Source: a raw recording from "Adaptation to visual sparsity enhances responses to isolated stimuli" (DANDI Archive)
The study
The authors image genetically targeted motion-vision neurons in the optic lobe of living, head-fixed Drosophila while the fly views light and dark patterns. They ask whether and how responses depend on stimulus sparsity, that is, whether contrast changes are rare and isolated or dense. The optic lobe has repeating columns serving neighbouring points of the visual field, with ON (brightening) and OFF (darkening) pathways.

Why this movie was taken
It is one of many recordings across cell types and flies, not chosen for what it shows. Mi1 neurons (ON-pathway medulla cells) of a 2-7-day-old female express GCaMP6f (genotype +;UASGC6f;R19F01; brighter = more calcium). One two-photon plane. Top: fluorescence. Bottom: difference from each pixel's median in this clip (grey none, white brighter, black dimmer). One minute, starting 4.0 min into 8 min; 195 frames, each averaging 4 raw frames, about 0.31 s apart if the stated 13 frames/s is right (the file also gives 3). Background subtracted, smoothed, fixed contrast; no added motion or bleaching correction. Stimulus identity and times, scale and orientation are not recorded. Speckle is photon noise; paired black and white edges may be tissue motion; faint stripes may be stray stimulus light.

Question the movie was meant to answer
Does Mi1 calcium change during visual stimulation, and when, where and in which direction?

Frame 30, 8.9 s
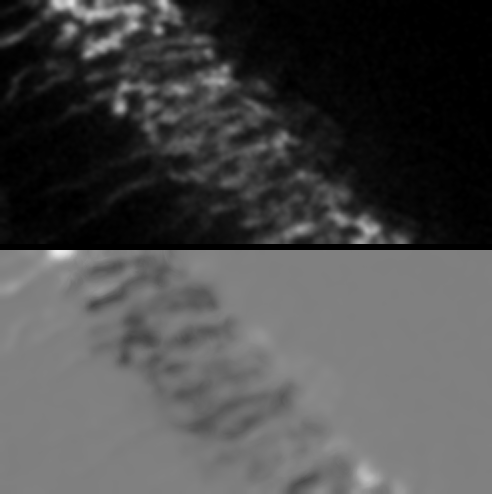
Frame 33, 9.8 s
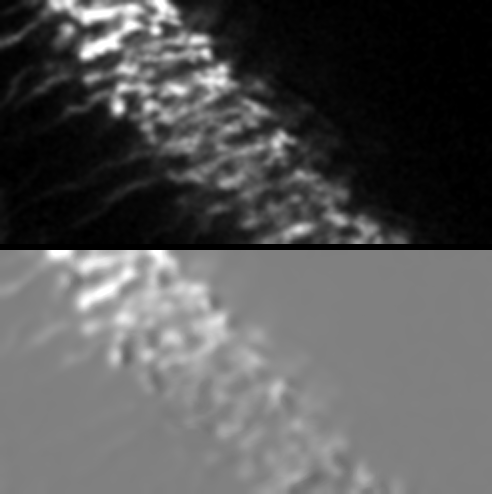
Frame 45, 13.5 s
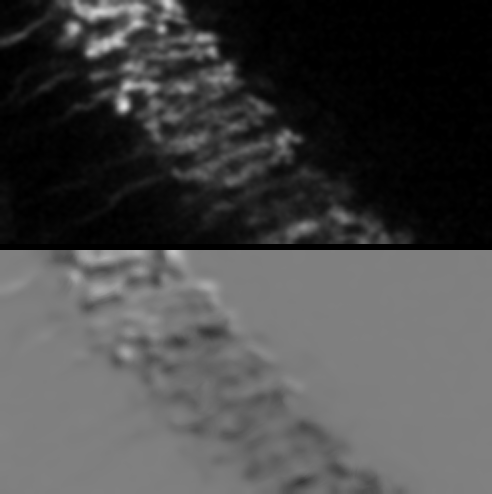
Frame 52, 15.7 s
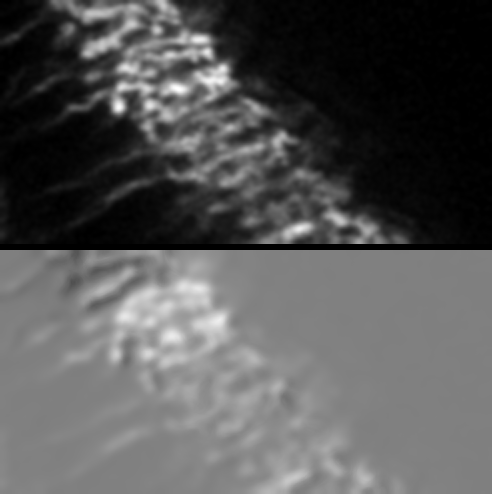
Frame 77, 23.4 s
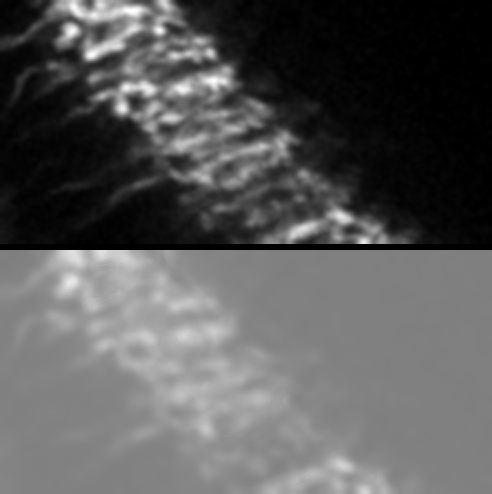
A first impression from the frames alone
Hidden cycle of about 7.2 s: roughly 5 s of driven activity, then about 2 s of draining. Read together, the notes give a regular schedule that no single note states. Episodes of rising calcium start near 7.7, 15.1, 22.2, about 29.8 (weak, middle only), 36.6, 44.0, about 50.5-52.0 and 58.2 s, or every 22-25 frames. Array-wide falls start near 12.9, 20.3-20.9, 27.4, 34.2, 41.2, 48.9 and 55.7 s, at a similar spacing. Each episode has its own character: broad steps, far-to-leading waves, broad elevation, weak patchy activity, leading-to-far waves, isolated far-to-leading waves, broad steps, weak pulses. Inference: the cycle is the stimulus trial structure (a moving or patterned epoch, then a pause), so stimulus times may be recoverable from calcium alone. The transient at 3.1-5.2 s would fall late in an earlier epoch. The cycle weakens the spontaneous or arousal explanation, since a behavioural rhythm would not readily keep this timing while changing spatial pattern.

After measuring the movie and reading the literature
Stray screen light confirms a seven-second stimulus cycle
In one fly's recording, calcium in visual neurons tends to rise and fall on a cycle of about 7 seconds, and faint stripes outside the cells, probably stray screen light, switch at the same moments in five of the nine cycle slots, so the cycle is very probably the timetable of the visual stimuli.

Mi1 neurons are columnar cells of the fly's ON pathway. In this minute their calcium rises and falls across the whole array. The first reader proposed a cycle of about 7.2 s set by stimulus presentations and pauses. First, the limits: no stimulus log exists in the file, the other seven minutes were unavailable, and calcium alone gives only moderate support. Six of 15 calcium rises start off the cycle, and the autocorrelation at 46 frames (0.60) exceeds that at 23 (0.17).

The cycle is nevertheless there. All 16 positions along the array peak near 23 and 46 frames, and the rate of change peaks at 23, 45, 69, 92 and 115. Seven of nine slots have a rise at the expected time. The larger 46-frame peak fits the irregular order of strong and weak slots.

A second signal makes the case. The cell-free corner shows faint horizontal stripes, visible at high gain and probably stray projector light. Their strength falls about four-fold at frames 26, 50, 71, 119 and 166 and returns at 43, 66, 89, 135 and 181. The drops fit a 23.3-frame comb within 0.7 frame (p=0.004). In five of five such slots calcium starts rising 0-2 frames later, and starts falling within two frames of the stripes' return. Adding the light and noise of stripe-free frames to striped frames does not hide the stripes (0.031 of 0.033 remain, against 0.009), and a far corner gives the same five drops. An injection into clipped frames lost half its amplitude, so complete absence of stripes is not claimed. 

Could processing have made this? Background subtraction removes one number per frame, so it cannot create row stripes or this rhythm (inference). Four-frame averaging might cancel stripes if screen flicker changed frequency; that would still mark a screen change.

"Five seconds active, two draining" fits five of nine slots. The others show a mid-slot transient (frame 12), almost nothing (96), an isolated wave (142), or a cut-off slot (189); stripes give no edges there, so their times are extrapolated. Mean calcium is 1.11-1.53 in the five stripe-free slots and 0.45-0.98 in three complete striped ones. That these are dense and sparse stimuli is a guess.

None of five other movies shows the 23-frame cycle; three show a looser link of screen light to calcium. The claim is for this clip only.

The nearest paper opened, PMC13211874, already shows stimulus-locked Mi1 transients and plateaus, and pauses are routine. The source's full text was not found. The biology is ordinary; what remains is a practical way to recover missing stimulus times.

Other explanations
1) Spontaneous, arousal or behavioural rhythm: would not switch stripes outside the cells in step with calcium in 5 of 5 slots. It may still add to the 6 of 15 off-comb rises. About 2% as cause of the cycle. 
2) Stripes merely masked by scattered fluorescence: adding the extra light and noise of stripe-off frames to stripe-on frames and requantising leaves 0.031 of 0.033, against 0.009 in real stripe-off frames (AUC 0.97). A far corner gives the same 5 drops within 1 frame, with no amplitude-calcium correlation within either state (0.06, -0.03). Against my reading: an earlier injection into clipped, 8-bit stripe-off frames recovered only about half the amplitude (0.0081 of 0.0157; 0.0096 of 0.0203), so true zero cannot be claimed; and stripe strength correlates with calcium overall (-0.54) and with dark-field mean (-0.66). About 1-2%. 
3) Stripes cancelled by 4-frame averaging when flicker frequency changes, light level unchanged: cannot be excluded, but is still a screen change, so timing holds; it weakens the dense/grey inference. 
4) 46-frame period with sub-epochs: calcium alone allows it; stripe drops at 26, 50, 71 argue against. About 2%. 
5) Tissue motion: shifts SD 0.6 and 1.9 px, max 5.7; correlations -0.15 and 0.34. The 0.34 is not nil but cannot make several-fold, array-wide changes; under 1%.

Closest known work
Nearest, PMC13211874 (opened): Mi1 GCaMP6f; full-field light onset gives a transient then a sustained plateau; 5 s flashes; grey interleaves used as baseline for noise. Same: cell, indicator, stimulus-locked rise and plateau. Different: stimuli known, other laboratory, no timing read from stray light in the passages read. 
PMC8371135 (opened; passages): 2 s flashes interleaved by 4 s intermediate background. Same: presentation-and-pause design. Different: Tm9 and T5, other timing. 
PMC10082110 (not opened, abstract only): temporal characteristics of DLP projectors; background only. 
Left as new: only the recovery of this file's missing timing from stripes in stray light, in one clip.

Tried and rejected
Calcium folding over 14-48 frames chose 45.4, not 23. Recurrence: after removing position and time means, slot-to-slot correlations are at most 0.26, so no repeated stimulus was shown; with spatial-residual lag correlation also near zero at 45, the cycle is in array-wide timing, not in a repeated spatial pattern. Bottom-left dark region: gave the opposite result (0.026 on, 0.047 off, AUC 0.20); rejected because its background is 5-7 times brighter and doubles with fluorescence, so it measures structure, not stripes. Dark-field mean as clock: follows calcium scatter in the main movie. Stripe clock in rec_16123868 and rec_16123825: no dominant stripe peak. In rec_16123913 stripes flicker over threshold many times after onset and give no schedule.

